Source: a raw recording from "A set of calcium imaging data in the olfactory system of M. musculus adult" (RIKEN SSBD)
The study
In vivo two-photon GCaMP imaging of the adult mouse olfactory system (sensory neurons, their axon terminals, and mitral/tufted cells), comparing activity during nasal airflow and during odors at several dilutions.

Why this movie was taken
It is one trial of a series that includes odor and increased-airflow trials; it was not chosen for what it shows and may be uneventful. It is labelled amyl acetate 1:2000 (inferred from 'aa2000'). The tissue is olfactory bulb glomeruli, inferred to be mitral/tufted cell dendrites; GCaMP variant not recorded. Artificial sniffing, one cycle per 0.6 s, is inferred. Stimulus times are not recorded; onset at about 43 s is inferred from other trials and unconfirmed here. Both panels show the same 509 x 24 µm strip (0.66 µm per pixel, enlarged 3x). Top: fluorescence in gray, fixed contrast. Bottom: dF/F against the mean of 36-41 s, blurred: black no change, red +30%, yellow +80%, white +150% or more, blue -25%, cyan -50%. 264 frames, 0.106 s apart, each the mean of 3 scans, cover 36.0 to 63.9 s of a 70 s recording. Motion and bleaching are not corrected, so shifts or fading can appear as dF/F changes.

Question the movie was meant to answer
Does fluorescence in this strip change during the trial, and if so when, where and in which direction?

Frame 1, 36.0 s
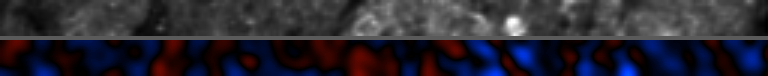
The strip crosses the glomerular layer of the olfactory bulb, where sensory axons carrying the same odorant receptor converge on the apical dendritic tufts of mitral and tufted cells. Here GCaMP probably sits in those tufts, so its fluorescence reports calcium entering as sensory glutamate depolarizes the dendrites and the cells spike. Local interneurons normally shape this drive and can also suppress it. Because some olfactory sensory neurons are known to respond to airflow itself, the tufts may already be active with each artificial sniff, and amyl acetate could raise or lower that ongoing activity differently in each glomerulus.

At present the tissue appears to be in its pre-odor state, about 7 s before the inferred onset. Rounded, mottled territories of neuropil separated by darker gaps look like several glomeruli cut in section, and one compact, very bright body about 12 µm across could be a tufted or juxtaglomerular cell soma, or a thick dendrite. Small increases and decreases in dF/F intermingle on a scale finer than a glomerulus, so no whole glomerulus is clearly activated or suppressed. Noise and slight tissue motion could explain this patchwork; a single frame cannot reveal whether sniff-locked activity is present.

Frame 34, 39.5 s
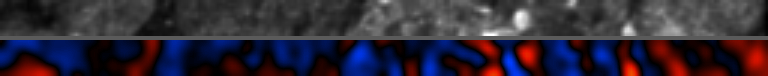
The mitral/tufted tufts are already pulsing with the artificial sniff before any odor is expected. In the territory just beyond the soma-like body, calcium swings by about 5% above and below its mean once per 0.6 s cycle; the central glomerulus and the glomerulus near the opposite end swing by about 3% in step with it. The far-end tuft pulses at the same rate but about 0.2 s earlier, so its brief, broad rise at 39.0 s fits this rhythm. Sniffed air itself probably drives it, since airflow activates sensory axons in many glomeruli (PMC13116878). The dim territory before the central glomerulus has no clear rhythm, which argues against a shared flicker of brightness.

The tissue has also moved. Until about 38.3 s the cells nearly hold their positions; by 39.5 s the bright soma-like body and the glomerular borders have shifted the same way by roughly 5 to 6 µm, and a bright process and a second small bright structure have entered at the strip's edge. Each bright structure now has an apparent rise on its leading side and a fall on its trailing side, which displacement predicts. The baseline average spans both positions, so the steady patchwork, now partly reversed in sign, probably reflects this offset more than noise. Breathing, swallowing or a muscle twitch could cause the movement, but the frames cannot identify it.

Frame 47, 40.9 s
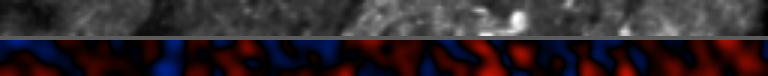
The bulb is still in its pre-odor state: no glomerulus shows a sustained calcium rise or fall, but the sniff-paced pulsing continues. The tissue is relaxing partway back from its earlier displacement: the bright soma-like body and its small bright neighbor have both drifted back by roughly 2 µm, less than half of the original shift. The paired gains and losses around them weaken but keep their places, as expected if displacement produced them.

The bright process now looks continuous with the body, which favors a labeled tufted or juxtaglomerular cell with a thick dendrite, though a single looping dendrite remains possible.

The central glomerulus dips near 40.0 and 40.7 s and recovers near 40.2 and 40.9 s, about one 0.6 s cycle apart, each time by several percent. The territory beyond the soma-like body keeps nearly the same phase, whereas the far-end tuft leads by about 0.2 s. Glomeruli that keep different phases while the cells show little movement at this rate point to sniff-driven sensory input rather than noise or a rhythmic focus shift; imaging elsewhere also finds mitral and tufted cells locked to the sniff without odor, at different phases (PMC7378796).

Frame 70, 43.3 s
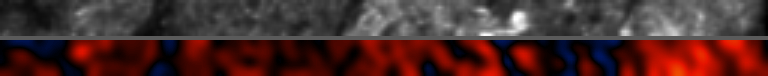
Mitral/tufted dendrites now appear to be taking up calcium across several glomeruli at once, a step well above the sniff-paced swings seen so far. The far-end glomerulus leads in size: between 43.1 and 43.3 s it climbed from about +5% to about +20% averaged across its neuropil. The central glomerulus, the dim territory before it and the glomerulus near the opposite end rose more weakly in that same step, to about +7 to +11%.

The cells held nearly still while this happened, so lateral displacement does not explain it. The soma-like body and the territory beyond it keep their old paired pattern with little added gain, which argues against a uniform brightening, though a focus shift is not excluded.

The timing fits the inferred stimulus onset: sensory axons are probably releasing more glutamate, most strongly onto the far-end tuft. Amyl acetate could be the cause, but in an increased-airflow trial of this same strip most of these glomeruli also rise near 43.1 s, so onset alone cannot separate odor from airflow. Persistence is still untested.

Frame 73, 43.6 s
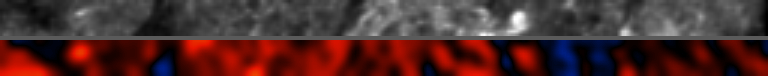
The glomeruli are now diverging. The far-end tuft loses its calcium rise, while the dim territory before the central glomerulus and the tissue at the opposite end keep gaining. Between 43.4 and 43.6 s the far-end neuropil falls from roughly +20% to about +5%. Over the same 0.2 to 0.3 s the dim territory climbs stepwise to about +17%. At the opposite end, one slender process, probably a dendritic branch, stands out in its glomerulus, and the territory at the very edge climbs to about +13%. The central glomerulus stays modestly raised, and the territory beyond the soma-like body dips, on its usual sniff rhythm.

The cells barely move, and the opposite signs argue against a global brightness change, though a slight tilt in focus could contribute.

The far-end rise, which I read as the largest response, was brief and is probably one sniff-driven burst, perhaps cut short by periglomerular inhibition. In other recordings mitral and tufted cells lock to different sniff phases (PMC7378796), which could explain part of this staggering. Stimulus input recruiting the dim and edge territories more slowly is equally possible; repetition every 0.6 s at the far end would favor sniff locking.

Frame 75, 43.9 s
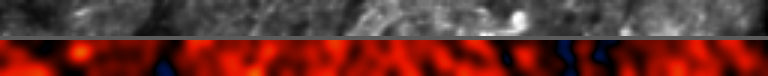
The far-end glomerulus takes up calcium a second time, which favors sniff-locked drive of its mitral/tufted tuft over a response that ended. Its neuropil climbs in two steps, from about +5% at 43.6 s to about +20% at 43.9 s, close to one artificial sniff cycle after its previous high. The loss at 43.6 s now looks like the trough between sniffs, so the divergence I described was probably mostly a difference in phase or modulation depth.

The central glomerulus also strengthens, while the dim territory before it stays raised and gains slightly, both to about +20%, without an obvious trough. Sustained sensory input or slower calcium clearance could hold the dim territory up. The dip beyond the soma-like body turns into a small rise, so lasting suppression there is not supported.

The cells stay in place, and the same 0.6 s rhythm was present before 43 s in several glomeruli at different phases, so a rhythmic focus shift is a weak explanation. The stimulus probably strengthened each sniff's drive, but one repeat cannot say whether odor or airflow did so.

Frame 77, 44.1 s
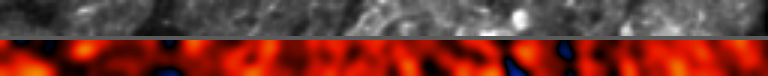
The far-end glomerulus is still taking up calcium, and its second rise now exceeds the first. The mitral/tufted neuropil there steps up again by 44.0 s, to about +30% on average with higher patches, then roughly holds at 44.1 s. Sniff spacing of about 0.6 to 0.7 s remains plausible. A larger second peak would fit stimulus-driven receptor input building on residual dendritic calcium.

The territory beyond the soma-like body joins in only now: it rises from about +4% to +13% in the same step, one sniff after the other glomeruli began. The central glomerulus and the dim territory before it reach their highest levels, about +22%, though more patchily. At the opposite end the edge territory reaches about +19%, and the slender process in its neighbor brightens further.

The tissue shifts by about a micrometer in that first step: the soma-like body separates visually from its process, and a loss deepens beside it. That loss is probably displacement, not inhibition. Displacement this small cannot account for the broad far-end gain, which remains when the tissue positions are aligned.

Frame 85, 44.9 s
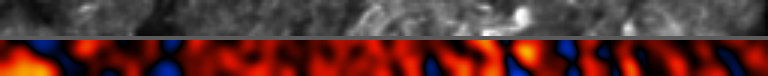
The far-end glomerulus pulses a third time, more weakly, which strengthens the case for sniff-locked calcium in its mitral/tufted tuft. Its neuropil falls to about +16 to +19% by 44.3 to 44.4 s, recovers to about +25% at 44.5 to 44.6 s, then falls to low, patchy values by 44.8 to 44.9 s. Highs near 43.3, 44.0 and 44.6 s match the 0.6 s cycle. The smaller third peak weakens my idea that calcium was building from sniff to sniff; odor drive may be adapting, or inhibition may be growing. The territory beyond the soma-like body and the glomerulus near the opposite end pulse again near 44.6 s too.

The dim territory before the central glomerulus stays raised at roughly +20%, easing slightly at the end, so its elevation outlasts the far-end troughs. Slower clearance or steadier sensory input could explain this.

At the opposite end, the edge territory climbs to nearly +30% on average by 44.4 s, with a hot spot near +75%, and persists. The tissue moves by 2 to 3 µm at that time and exaggerates the hot spot, but the territory was already rising from 43.3 s while the cells were still, so much of this is probably a slow calcium response. The pair beside the soma-like body remains mostly motion.

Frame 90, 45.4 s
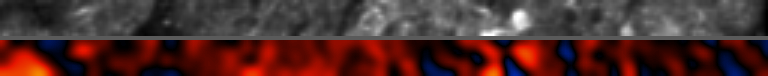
The far-end glomerulus produces at most a weak fourth pulse, so sniff-locked calcium in its mitral/tufted tuft seems to be shrinking. Its neuropil fills in to roughly +12% at 45.1 to 45.2 s, about 0.6 s after the last high, then turns patchy and near baseline by 45.4 s. The decline is not shared by all: in the same sniff the territory beyond the soma-like body reaches about +14% and the glomerulus near the opposite end about +17%, as high as before. Receptor adaptation or synaptic depression specific to the far-end input, or local periglomerular inhibition, would fit better than a weakening of every sniff, but frames alone cannot separate these.

The dim territory before the central glomerulus stays raised at about +14%, more evenly than before, still without clear troughs. The central glomerulus slips to about +9%, and its small patch of loss spreads slightly at the end.

The soma-like body drifts back by 2 to 3 µm while the hot spot at the opposite end eases to about +45%. Displacement therefore inflated that spot, yet the edge territory still averages nearly +20%, so its calcium probably remains raised.

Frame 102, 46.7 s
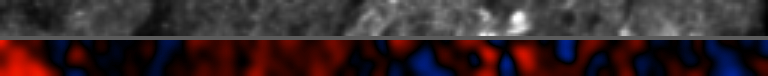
The glomeruli are losing calcium overall, and the remaining activity still follows the sniff. The dim territory before the central glomerulus falls from about +14% toward +8%, with dips at 46.1 and 46.7 s and a partial recovery between them. Those dips are one 0.6 s cycle apart, so this tuft may carry a shallow sniff rhythm on its slower calcium level.

The far-end tuft gives only a faint, broad rise near 46.4 s, then turns patchy and low, which continues its decline. Weaker receptor input, synaptic depression or growing inhibition could all reduce these responses. The glomerulus near the opposite end and the territory beyond the soma-like body dip at the same moments as the dim territory and rise between them, which suits the shared sniff drive already present before 43 s.

The hot spot at the opposite end eases to about +30%, but the edge territory around it holds at about +14% now that the tissue is back near its position before 43 s. Displacement therefore cannot explain that elevation, and a sustained calcium rise like that of the dim territory is more likely. The paired signal beside the soma-like body weakens and is probably mostly displacement, so its loss is not clear evidence of inhibition.

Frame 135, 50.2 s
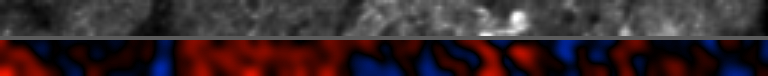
The mitral/tufted tuft in the dim territory before the central glomerulus holds its calcium above baseline instead of continuing to decay. Its neuropil stays broadly at about +10% through 49.0 s, dips to about +5% at 49.6 s, then returns to about +11 to +12% by 50.1 to 50.2 s. The edge territory at the opposite end behaves alike, staying near +10% with the cells close to where they were before 43 s. Some 7 s after the inferred onset, continued sensory drive is likelier than slow clearance alone, because calcium rises again after the dip. In an increased-airflow trial of the same strip the dim territory is back near baseline by this time, so lasting odor drive is a reasonable guess, from one trial of each kind.

The sniff rhythm continues. The glomerulus near the opposite end and the territory beyond the soma-like body swing by about 3% every 0.6 s, and the far-end tuft, now weak, pulses at the same rate but roughly 0.15 s earlier, reaching about +12% at 48.1 s. The central glomerulus stays only slightly raised.

By 50.2 s the soma-like body rejoins its process and the loss between them vanishes, so tissue movement may add to the dim territory's last gain.

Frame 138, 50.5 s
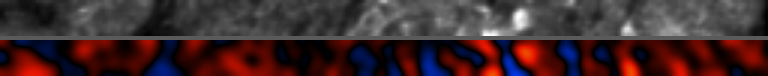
The bulb tissue shifts abruptly again, so the latest gains are probably displacement for the most part, with perhaps some calcium entry in the mitral/tufted tufts. The cells stay almost still until 50.4 s; by 50.5 s the soma-like body has moved about 2 µm and separated from its process, and the rings of the central glomerulus sharpen. Loss deepens on the body's trailing side while gain on its leading side jumps to about +50%. Motion predicts that pairing, so I would not read it as a calcium burst or inhibition.

The far-end glomerulus rises in the same step, but in bright streaks. The glomerulus near the opposite end rises more evenly, to about +7%, on the next beat of its 0.6 s rhythm, so a sniff-driven pulse is likely there, though movement may add to it.

The dim territory before the central glomerulus gives up its 50.2 s gain by 50.3 s, before the shift, then turns patchy but remains at about +7%. That peak was therefore transient; only the lower, lasting elevation still suggests continued drive or slow calcium clearance.

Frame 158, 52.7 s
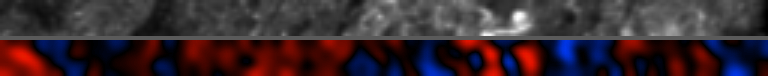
The bulb tissue shifts further and then relaxes, while the mitral/tufted tuft in the dim territory before the central glomerulus keeps a modest calcium elevation. Through 51.6 s the soma-like body creeps 1 to 2 µm, and its paired gain and loss deepen to about +60% and -35%. The body then returns, rejoins its process by 52.3 s and the pair weakens.

The dim territory stays at about +6 to +11% across both positions. The edge territory at the opposite end does much the same: its hot spot sharpens to about +45% with the movement and fades after it, but its average stays near +10 to +14% even when the cells are back in their earlier place. Sideways motion therefore explains neither elevation well, and bleaching would lower both. Lingering stimulus drive remains plausible for this pair, as does slow calcium clearance; an increased-airflow trial of the same strip shows little of either elevation by now, which favors odor.

The territory beyond the soma-like body drifts to a few percent below baseline while still pulsing with the sniff. The far-end glomerulus goes from streaks to weak patches, with loss at its outer edge. Its gain at 50.5 s was thus probably mostly motion.

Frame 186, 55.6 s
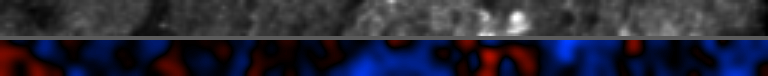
The mitral/tufted tufts now lose calcium in several glomeruli, and the two long elevations end together. The dim territory before the central glomerulus stays raised at about +8 to +10% through 53.6 s and near +6% at 55.2 s, then drops to baseline by 55.5 s. The edge territory at the opposite end falls from about +8% to +3% in the same half second. A step this quick and shared suggests that the stimulus drive is ending, some 12 s after the inferred onset.

The central glomerulus behaves differently: it slips below baseline from about 53.8 s and reaches about -8% by 55.6 s, in a broad sheet rather than motion-like pairs. The territory beyond the soma-like body has been sinking since about 53 s and is near -10%. The far-end tuft rises weakly at 54.7 s, then sinks again.

After a shift of about 1 µm by 53.2 s, the soma-like body nearly holds its place, so sideways movement explains this decline poorly; bleaching should be slower. Reduced sensory drive or inhibition could lower the central and neighboring tufts. An increased-airflow trial of the same strip shows the same two territories sinking from about the same time, so amyl acetate is not required for it.

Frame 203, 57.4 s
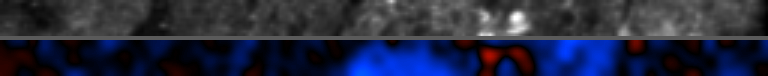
The central glomerulus does not recover over the next three sniff cycles, so its calcium loss is more than one trough: its mitral/tufted tuft still pulses every 0.6 s, but around a falling level that takes it from about -8% to about -15%. The territory beyond the soma-like body falls in the same way, to about -16%. Loss of ongoing sensory drive or periglomerular inhibition could lower both. In other work, suppressed mitral/tufted calcium nearly always came with reduced glutamate input (PMC8059884), which favors lost drive.

The body and its process join by 56.3 s and separate again by 57.4 s, a shift of about 1 µm. The central loss spans both positions, and it remains when compared with earlier frames at matching positions, so sideways displacement is not the cause; a small shift in depth is harder to exclude.

The glomerulus near the opposite end lifts at 55.9, 56.6 and 57.1 s, as the central loss eases, which is the sniff rhythm seen since before the stimulus. The far-end tuft's weak rise near 56.4 s may be one of its sniff pulses. The dim territory stays near or slightly below baseline, so its long elevation has ended.

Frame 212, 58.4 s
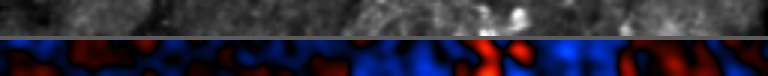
The central glomerulus regains part of its lost calcium in two steps that follow the sniff. Its mitral/tufted tuft moves from about -15% to -11% at 57.6 s, falls back to about -15% by 58.0 s, then reaches about -8% at 58.4 s. The glomerulus near the opposite end and the territory beyond the soma-like body rise with it at nearly the same moments, and the 0.6 s rhythm that was present before the stimulus continues here, so these are probably sniff pulses riding on a lowered level rather than a return of lost input.

The first step coincides with a shift of about 1 µm that rejoins the soma-like body to its process, and the second comes as that connection thins again, so displacement alone does not predict the loss.

The territory beyond the body stays at about -14 to -18%: lasting loss of drive or suppression remains possible, and focus drift is not excluded. The dim territory stays patchy near baseline, which sets a limit on how much bleaching could contribute.

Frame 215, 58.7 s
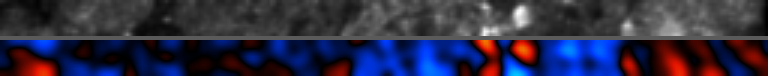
The central glomerulus loses most of its recent recovery as the next sniff trough arrives. Its patchy deficit becomes broader and deepens from about -8% to -16%, mostly from 58.6 s, while the territory beyond the soma-like body falls from about -14% to -20% and the glomerulus near the opposite end gives up its modest rise. A shared low about 0.3 s after the last high suits the 0.6 s cycle.

However, the tissue also slips by roughly 2 µm, mostly across the strip. The soma-like body shifts sideways, a bright spot enters at the strip's edge, and the body's paired gain and loss strengthen to about +50% and -35%. The far-end tuft breaks into oblique streaks of gain and loss, and a local patch in the edge territory at the opposite end brightens without a broad gain. These are probably displacement, not calcium entry, so movement may add to this trough. The dim territory stays patchy and close to baseline.

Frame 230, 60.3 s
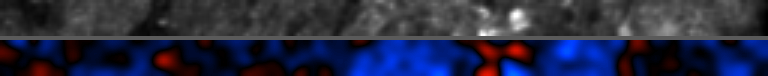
The central glomerulus stays low for more than two further sniff cycles, its mitral/tufted tuft pulsing between about -13% at the highs and -18% at the lows. As the tissue settles, its patchy deficit smooths into a sheet across the neuropil. The territory beyond the soma-like body pulses likewise, between about -13% and -20%. The soma-like body drifts back by 2 to 3 µm, its paired signal weakens to about +30%, and the edge patch at the opposite end fades. Displacement therefore explains those paired signals better than these broad losses. Reduced sensory drive or periglomerular inhibition could sustain them; the dim territory sits only about 3 to 4% below baseline, so bleaching common to the strip can account for only a small part.

The far-end tuft loses its motion streaks by 59.6 s, then rises broadly to about +7% at 60.0 to 60.1 s and drops by 60.3 s, while the body barely moves. One weak sniff-driven pulse is the likely reading, since this tuft has carried the same 0.6 s rhythm before.

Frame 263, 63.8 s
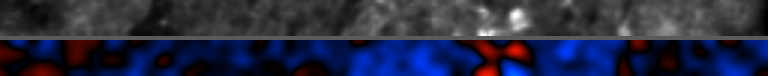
The central glomerulus stays low to the end of this interval, so its mitral/tufted tuft has now held a calcium deficit for about 8 s. It pulses with the sniff between about -10 to -12% at the highs, such as 62.6 s, and -16 to -18% at the lows, so sniffed air still drives it around a lower level. The territory beyond the soma-like body does the same between about -13% and -20%. Reduced sensory drive or lasting inhibition could maintain both. The dim territory ends near -5% and the edge territory at the opposite end near baseline, so bleaching explains little. The central neuropil keeps its fine texture, which argues against strong defocus, though a small depth offset remains possible.

The far-end tuft still pulses weakly: to about +5% at 60.6 and 61.1 s, +9% at 61.8 s and +5% at 62.3 s, then settles slightly below baseline by 63.1 s. These highs are about one sniff apart and their rhythm matches the other glomeruli with its usual lead, so weak airflow-driven input probably persists there.

No glomerulus shows a new response like that near 43 to 44 s.

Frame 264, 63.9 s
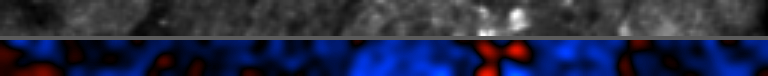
The mitral/tufted tufts end the movie without a new response. In this last 0.1 s step the central glomerulus slips from about -13% to -15%, while the glomerulus near the opposite end drops by about 3% and the far-end tuft by 1%. The soma-like body barely moves. One step this small could be flicker, but a fall in several glomeruli just after their high near 63.7 to 63.8 s is what the ongoing 0.6 s sniff rhythm predicts.

Over the whole trial, the best candidates for odor-driven calcium entry are the repeated far-end pulses from about 43 to 45 s and the long elevation, until about 55 s, in the dim territory and the edge territory at the opposite end. An increased-airflow trial of this strip rises at the same time but gives one large far-end pulse and a dim-territory rise that mostly decays within about a second. The late deficit of the central glomerulus and the territory beyond the soma-like body occurs in that trial too, so it probably is not specific to amyl acetate; lost sensory drive after the stimulus or lasting inhibition could each produce it.

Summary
In each olfactory bulb glomerulus, sensory axons carrying one receptor type excite mitral/tufted dendrites. GCaMP, inferred to be in those dendrites, reports the resulting calcium entry, which sniffing can pace and local inhibition can restrain. Throughout the trial, including before 43 s, several glomeruli pulse every 0.60 s with the artificial sniff: most strongly the territory beyond the soma-like body (about 5% either way), also the central glomerulus, the one near the opposite end and the far-end tuft, which leads by about 0.2 s at rest. The tissue shifted by 5 to 6 µm around 39 s. Between 43.1 and 44.1 s calcium rose in every glomerulus examined. The far-end tuft (the side beyond the soma-like body) pulsed near 43.3, 44.0, 44.6 and 45.1 to 45.2 s, about +20, +30, +25 and +12%, and then weakened. The dim territory before the central glomerulus peaked near +23% and, with the edge territory at the opposite end, stayed at about +5 to +15% until a quick drop at 55.2 to 55.5 s. From about 54 s the central glomerulus sank to -10 to -18% and the territory beyond the soma-like body to -13 to -20%, both still pulsing, without recovery by 63.9 s. Further movements, notably at 44.3, 50.5 and 58.7 s, produced paired gains and losses that probably were not neural.

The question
Yes, fluorescence changes. It rises over most of the strip from 43.2 s, most at the far end and last in the territory beyond the soma-like body; a sustained rise remains until about 55 s in the dim and edge territories; then two neighboring territories fall below baseline. An increased-airflow trial of the same strip, opened for comparison, also rises near 43.1 s and shows a smaller late fall in the same two territories, so neither identifies amyl acetate. What that trial lacks is the series of large far-end pulses and most of the 12 s elevation: its dim territory peaks near +25% at 43.3 s and is mostly back within about a second. Those two features are the best candidates for odor drive, from one trial of each kind and with unrecorded stimulus times. Movement does not explain the elevation or the late fall, which both persist at matched tissue positions; a small depth shift is not excluded.

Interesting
1. Glomeruli are paced by the sniff without the stimulus and at different phases, while the dim territory between them shows almost no rhythm. Sniffed air probably drives sensory neurons to different degrees (airflow responses vary between glomeruli, PMC13116878), and mitral and tufted cells lock to different phases (PMC7378796). Confidence is high in the rhythm, moderate in the cause. Pausing the artificial sniff and recording its timing would test it.

2. Neighboring glomeruli differ in time course: the far-end tuft pulses for about four sniffs and fades, while the dim and edge territories stay raised for about 12 s. In other work, glutamate input to mitral/tufted cells likewise ranges from adapting to sustained (PMC8059884), so receptor input may set the difference; local inhibition or clearance could too. Confidence is moderate. Repeated odor and airflow trials with axon-terminal imaging would test it.

3. The late deficit follows glomerular borders and appears in both trials, while the dim territory stays within about 5% of baseline, so bleaching explains little. It could be lost sensory drive after the stimulus or lasting inhibition; suppressed mitral/tufted calcium usually accompanies reduced glutamate input (PMC8059884). Confidence is moderate in the deficit, low in its cause. Blank trials, glutamate imaging and local GABA receptor block would separate these.

